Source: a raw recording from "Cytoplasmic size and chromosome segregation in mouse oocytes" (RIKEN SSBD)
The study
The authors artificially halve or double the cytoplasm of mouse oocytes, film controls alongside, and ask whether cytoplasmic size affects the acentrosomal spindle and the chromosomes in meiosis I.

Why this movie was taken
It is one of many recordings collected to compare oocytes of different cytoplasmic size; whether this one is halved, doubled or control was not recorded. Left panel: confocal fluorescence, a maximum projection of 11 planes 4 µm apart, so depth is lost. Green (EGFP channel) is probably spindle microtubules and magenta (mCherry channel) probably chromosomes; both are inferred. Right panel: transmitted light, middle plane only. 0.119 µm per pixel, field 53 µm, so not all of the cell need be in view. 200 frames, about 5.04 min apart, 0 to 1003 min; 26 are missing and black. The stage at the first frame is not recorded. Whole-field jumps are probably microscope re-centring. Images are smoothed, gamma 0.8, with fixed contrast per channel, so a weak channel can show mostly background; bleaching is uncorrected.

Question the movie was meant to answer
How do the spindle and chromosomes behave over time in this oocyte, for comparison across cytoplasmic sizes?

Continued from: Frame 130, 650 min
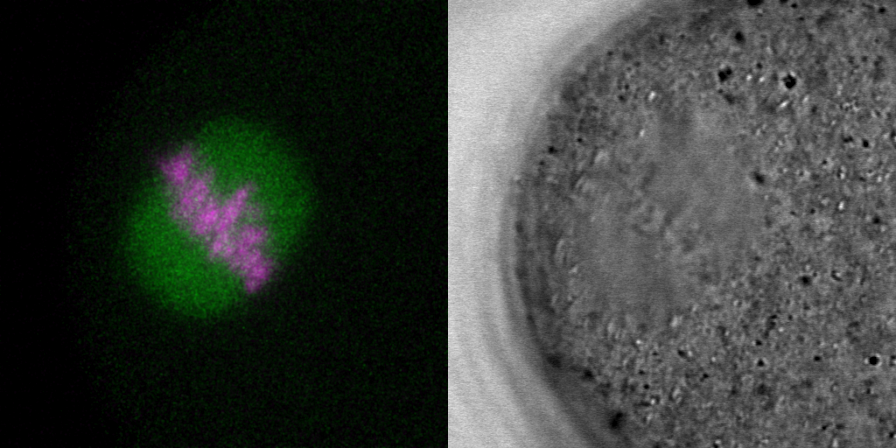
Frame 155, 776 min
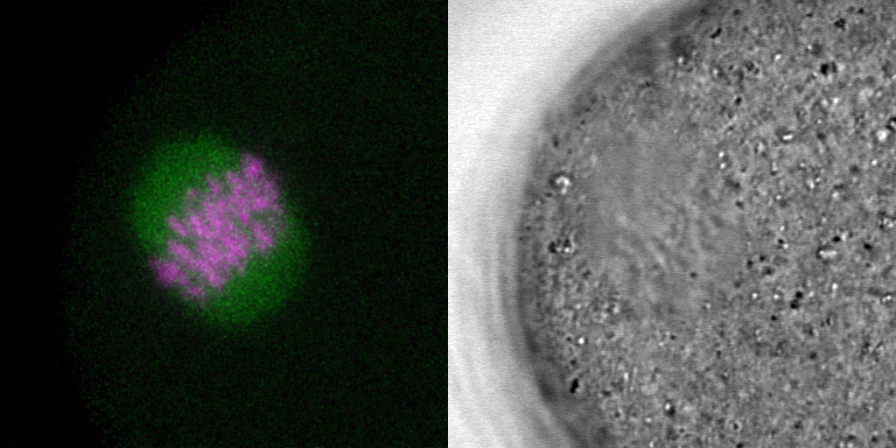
The oocyte is holding its meiosis II chromosomes in a metaphase-like band, as expected of metaphase II arrest. Over about two hours no gap opens across the plate, which strengthens the case for arrest, probably through Emi2. Individual chromosomes keep shifting: the projection toward the deeper pole at 650 min subsides, while another protrudes toward the opposite pole at 670 min, so kinetochore attachments are probably still being corrected.

The spindle also turns gradually, by roughly 95° in all. Its axis passes from oblique, through nearly parallel to the adjacent cortex around 716-736 min, to oblique the other way, so the opposite pole now lies nearer the cortex. Because that cortex keeps its position, simple in-plane rolling does not explain this; cytoplasmic flow or cortical actin could drive it.

After 736 min the band widens to roughly 10 µm and chromosomes become more distinct. Tilting of the disc-shaped plate probably contributes, but renewed misalignment or very early sister separation cannot be excluded.

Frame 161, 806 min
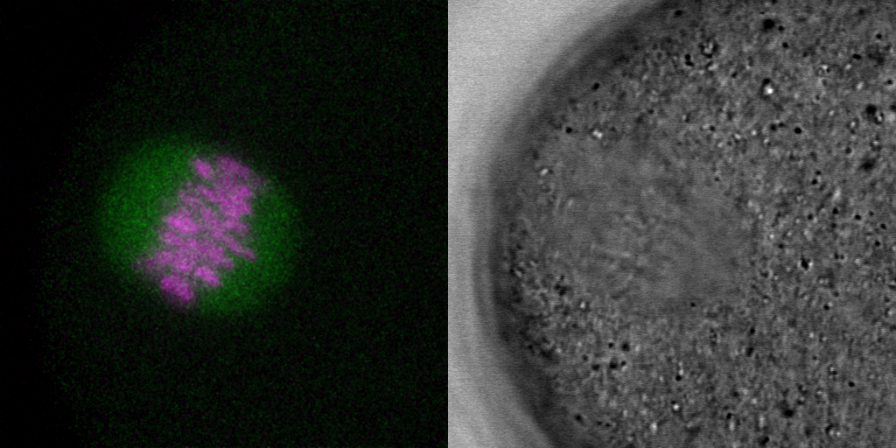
The oocyte is still holding metaphase II while its spindle keeps turning, so that one pole now faces the cortex nearly end-on. Band and presumed microtubules turn together by roughly another 15-20°, gradually, while the spindle stays about 24 µm long. Oocyte and spindle drift together in the field, so the spindle is not clearly migrating. Mouse eggs normally keep this spindle parallel to the cortex, held there by actin and cytoplasmic flow; that anchorage is perhaps weak here, though rolling may contribute to this smaller turn.

The chromosome band loosens and tightens rather than steadily opening. One or two chromosomes protrude toward the cortex-facing pole at 781 min, then draw back; the band narrows to roughly 7 µm at 796 min and broadens again by 806 min. This weakens the earlier possibility of very early sister separation and favours plate tilt plus small oscillations as kinetochores rebalance their pull. No gap divides the plate, consistent with continued arrest.

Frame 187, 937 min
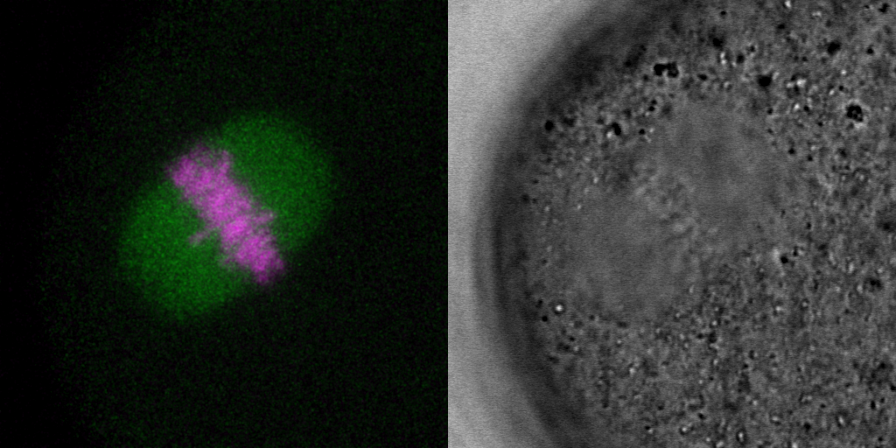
The oocyte keeps its metaphase II arrest, and its spindle keeps turning in the same sense, past the pole-on position of 806 min, to lie obliquely on the other side. Plate and presumed microtubules turn together by about 60°, roughly 25° by 852 min and the rest mainly after 892 min, while the cortex barely shifts. Added to the earlier turns, the axis has gone through nearly half a circle since 650 min: its tilt to the cortex is similar again, but the two poles have probably exchanged places. Such steady turning suggests weak anchorage to the cortex. Cytoplasmic flow or cortical actin could drive it, though three-dimensional rolling may contribute.

Chromosome alignment is still being corrected: one chromosome sits well off the plate toward the deeper pole at 852 min and is no longer separate by 892 min, probably after regaining balanced attachments. By 937 min the plate narrows from about 9-10 to 5-6 µm, with one small projection, while the spindle appears to lengthen from about 24-25 to 28 µm. Both changes fit the axis swinging into the imaging plane, which supports tilt as a major cause of the earlier widening. Some real tightening is possible. No gap divides the plate, so sisters have not visibly separated.

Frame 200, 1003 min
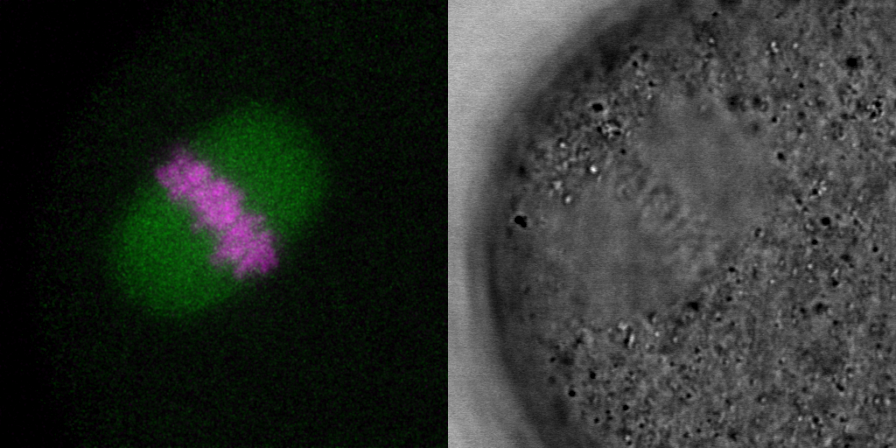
The oocyte ends the recording still in metaphase II, with one bipolar spindle and an undivided plate. This band has now lasted about 350 minutes without visible sister separation, strong support for a stable arrest, probably with Emi2 restraining APC/C.

Alignment still fluctuates. The small projection toward the cortex-nearer pole persists through 968 min, shrinks by 983 min and is no longer distinct at 993 min, probably as kinetochores rebalance their pull. Meanwhile the plate loosens and frays at its end nearer the cortex at 948-968 min, then narrows again to roughly 5 µm by 1003 min, although a few chromosomes still bulge from its deep end. Tilt may exaggerate this loosening, but not the loss of one local projection.

The spindle stays about 28 µm long and turns only slightly, remaining oblique to the cortex, so its larger rotations have subsided. Whether its chromosome number is correct cannot be judged from this projection.

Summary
A mouse oocyte must turn prophase-arrested chromosomes into an egg and a polar body, using a spindle that lacks centrosomes. This oocyte starts with two germinal vesicles (0 min). Both break down nearly together at 40-50 min, and their chromosomes join by 60 min in one mass that becomes a cloud of presumed microtubules. Chromosomes move to the surface of this mass (101-116 min) as it nears the cortex in projection, and it then elongates into a broad bipolar spindle about 40 µm long (141-156 min). A loose belt forms by 262-282 min while the spindle shortens to about 35 and then 30 µm (220-353 min), but bivalents keep leaving and rejoining the belt until about 474 min.

Homologues separate at 484-494 min, probably through APC/C and separase, on a spindle nearly parallel to the cortex. The spindle then turns almost perpendicular by 524 min while a furrow forms, and a large polar body is evident by 620 min. The oocyte builds a meiosis II spindle without visibly reforming a nucleus (575-595 min), aligns a plate by about 650 min, and holds it undivided to 1003 min, consistent with metaphase II arrest, although that spindle slowly turns through nearly half a circle.

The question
The movie answers the question partly. It shows the sequence clearly: ball-to-bipolar conversion (116-156 min), slow congression with spindle shortening (176-353 min), repeated misalignment (353, 368 and 454 min), anaphase (484-494 min), late rotation (494-524 min) and a lasting meiosis II plate (650-1003 min). Anaphase follows nuclear breakdown by just over seven hours, so imperfect alignment did not block it. That delay lies between those of two single-nucleus oocytes of the same date, about 7 and 8.5 hours. Bivalents misaligned at 454 min were largely back in the belt by 474 min.

The size comparison cannot be made from one unassigned oocyte. Two nuclei suggest fusion and doubled cytoplasm, but they also bring extra chromosomes: over 30 bodies resolve at 131-166 min, against about 20 in single-nucleus oocytes. The two effects are therefore confounded. Projection prevents an exact count or any judgement of segregation accuracy.

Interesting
1. Two nuclei supply one spindle (0-156 min). The single bipolar array could mean that chromosome sets pool their microtubule-organizing material when close together. I am confident of the merging, less of the cause. Its early 40 µm length is not clearly due to this, since one single-nucleus oocyte reaches about 37 µm before shortening. Label each parent's chromosomes differently, fuse oocytes with or without removing one nucleus, and count chromosomes.

2. The spindle enters anaphase nearly parallel to the cortex, with paired bulges, then turns about 75° during furrowing (494-524 min). Two single-nucleus oocytes do much the same, so this is not peculiar to two nuclei. Late rotation may rescue asymmetry, at the cost of a large polar body. The turn is well supported; its driver is a guess, though in meiosis II furrow ingression and cortical attraction rotate the spindle (PMC8448345). Film F-actin and myosin II in three dimensions, inhibit each acutely, and measure polar body volume.

3. The polar body builds its own array, which stretches with chromatin at opposite ends (595-625 min). Retained CDK1 activity could allow attempted division, but fragmentation is also possible here. A single-nucleus oocyte's polar body does pull its chromatin into two groups with stragglers and a notch between them, which makes attempted division more plausible. Keep the polar body in view with kinetochore, membrane and CDK1 reporters.

